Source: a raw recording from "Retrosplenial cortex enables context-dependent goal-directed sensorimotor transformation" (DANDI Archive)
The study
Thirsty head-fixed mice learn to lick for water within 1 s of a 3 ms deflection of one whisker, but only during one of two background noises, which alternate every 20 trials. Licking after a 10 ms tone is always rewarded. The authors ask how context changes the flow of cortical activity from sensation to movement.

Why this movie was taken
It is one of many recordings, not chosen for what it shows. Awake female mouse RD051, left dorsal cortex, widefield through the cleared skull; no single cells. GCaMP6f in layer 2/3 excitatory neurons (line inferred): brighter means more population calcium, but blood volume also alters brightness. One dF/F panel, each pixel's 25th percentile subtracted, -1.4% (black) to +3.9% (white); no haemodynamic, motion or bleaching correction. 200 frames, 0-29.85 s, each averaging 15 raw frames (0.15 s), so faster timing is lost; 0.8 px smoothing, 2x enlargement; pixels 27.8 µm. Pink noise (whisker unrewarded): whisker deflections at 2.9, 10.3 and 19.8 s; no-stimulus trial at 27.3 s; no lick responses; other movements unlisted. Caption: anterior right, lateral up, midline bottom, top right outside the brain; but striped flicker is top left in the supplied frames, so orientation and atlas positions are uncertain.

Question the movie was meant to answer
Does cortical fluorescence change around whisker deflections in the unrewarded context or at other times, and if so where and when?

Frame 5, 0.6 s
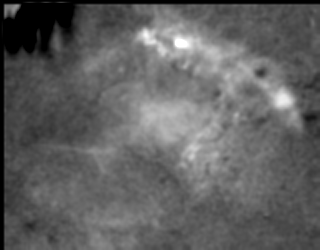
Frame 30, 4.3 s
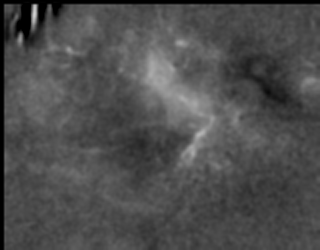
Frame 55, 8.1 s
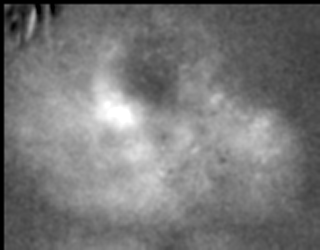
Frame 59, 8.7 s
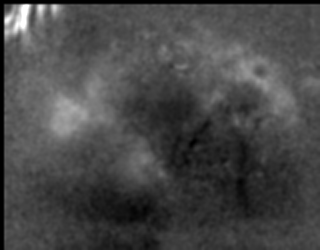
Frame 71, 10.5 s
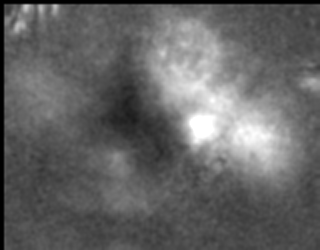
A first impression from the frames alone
The map after the 10.3 s deflection resembles a map that appeared before any touch. Seen: at 2.5 s, before the first touch, a lateral-to-anterior band is bright with an anterior core and a dim crescent posterior to it. At 10.5 s, just after the second touch, a similarly placed band, anterior core and dim crescent recur, with an added saturated central focus and weaker posterior activity. The anterior site is also active at 7.7 and 27.2 s without touch. Inference: the apparent response may be a repertoire pattern of linked orofacial and premotor cortex that touch can at most trigger. It could reflect a suppressed or covert mouth movement.

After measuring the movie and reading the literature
Map after a touch resembles touch-free maps
In one 30-second recording of one mouse, the broad cortical activity map just after one of three unrewarded whisker touches closely resembled maps seen at five other times away from any touch, so its outline alone cannot be called a touch response, although one small bright spot in it may still be one.

What could not be tested comes first: there is no face video, no raw 100 Hz timing, no haemodynamic correction and only one clip in which this map follows a touch. Cause and mouth movement are therefore open.

The observation holds. After 1 of 3 unrewarded touches (10.3 s), a lateral-to-anterior band with a relatively dim zone behind it appears, and a similar map was present at 2.1-2.55 s, before the first touch. Frames 17-18 and 71 correlate at about 0.75, and at 0.70 after broad gradients are removed, above the 99.9th percentile of separated pairs. The map also matches at 4.8, 7.05, 11.4 and 16.5 s, making five non-touch episodes. The movie is low-dimensional, however: 5% of covariance-matched random maps match the broad map as well, and other frames recur nearly as often.

How far this makes the post-touch map ongoing activity is less settled than the likeness suggests. With a template built only from non-touch episodes, the broad map was rising before touch (r 0.60 at 9.9 s), but its fine structure was not clearly so (0.19, then 0.09, then 0.49 in a bin that may contain the touch). The compact central focus made its largest local jump of the whole clip in the touch bin (rank 1 of 199). A touch contribution to that spot is thus quite possible, although a similar spot stands out at 13.05 s without touch.

Other touches do not reproduce the change: 0 of 9 in GCaMP movies. Only four of these lacked licks, and they are mixed (-0.41, +0.17, +0.08, -0.35). The whisker S1 site rose late at 10.3 s, but early S1 increments in other touches were mostly small and also occurred in 3 of 3 GFP touches, so I do not lean on this.

Simple lick-like movement is not supported: 0 of 7 lick maps in other movies resemble it. A smaller movement is untested.

The GFP movie matches the broad map at r = 0.77, so coarse likeness is not calcium-specific and blood or movement could produce it. Fine structure, size and speed separate the two. The fine map was absent at the same threshold from 5 of 5 other movies, including this mouse's own.

The source reports the averaged counterpart, stronger orofacial correlations before unrewarded trials, and recurring spontaneous motifs are known. What remains is one single-movie example and a caution: a map after touch needs its pre-touch history before it is named a response.

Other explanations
(1) Touch evoked or amplified part of the map, chiefly the central focus: about 45%, compatible with the main explanation. For: largest local jump in the clip is in the touch bin. Against: comparable focus contrast of 1.75% at 13.05 s without touch; 0 of 9 other touches matches. (2) The whole map is a true touch response and the likeness is coincidental: about 20%. For: (b)-(c) above. Against: five non-touch matches, broad pre-touch rise. (3) Small face or body movement drives the recurrent pattern: about 45% as its cause; untested without video. Image-flicker proxies correlate weakly (r 0.08, 0.22); 0 of 7 lick increments in other movies resembles it (r -0.43 to 0.10), which speaks against an ordinary lick, not against a smaller movement or one specific to this mouse. (4) Blood volume or brain motion: about 10% for the fine pattern, substantially more for the broad one. For: GFP broad r 0.77, 33 frames >0.5, slightly more than the main movie's 31. Against: GFP projection at most 0.36 versus 0.97%, band-pass 0.05 versus 0.39%, slower (0.75 versus 0.30 s). GFP is another mouse. (5) Generic low-dimensional mode suffices for the broad likeness: about 35% (5% null); less able to explain the band-pass match.

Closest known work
Nearest: PMC13313688 (opened, passages; the source). Same: task, dataset, orofacial coupling in spontaneous pre-stimulus activity. Differs: trial-averaged correlations; left as new here is only one example of a single post-touch map matching non-touch maps. PMC8285666, Esmaeili 2021 (opened, passages): wide-field whisker task; wS1/wS2 response then orofacial DECREASE in expert hit trials; differs from the increase at this no-lick touch. PMC5328594, 2017 (opened, passages): recurrent mesoscale GCaMP motifs in spontaneous cortex; same principle, no such task. PMC11136495 (opened, passages): repertoire of motifs tied to movement and arousal, 2-photon. PMC7026117 (opening of abstract only): spontaneous sensory motifs and sensory variability in somatosensory cortex, voltage dye. PMC7728401 (abstract only): separating evoked from ongoing activity in calcium data. Musall 2019 and Mohajerani 2013 were seen only as citations.

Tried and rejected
Repeated frames: none (at most 15% identical pixels). Clipping: about 1% of pixels or fewer; can flatten the focus, not create the band. Global brightness: likeness survives regression. Baseline choice (25th percentile): removed by time-mean subtraction. Averaging to 0.15 s cannot create the likeness but blurs whether the fine map began before touch. Excerpting: one 30 s clip limits recurrence and rate estimates. Uncorrected blood volume or motion could produce the broad likeness (GFP), less readily the fine one. Touch-locking: circular shift of three touches p=0.21, without 10.3 s p=0.74. Lick-like map: not found, 0 of 7. Withdrawn after rechecking: the missing S1 rise as strong evidence, the 87% rebuild against random maps, and the claim of a clear fine-scale rise before touch.

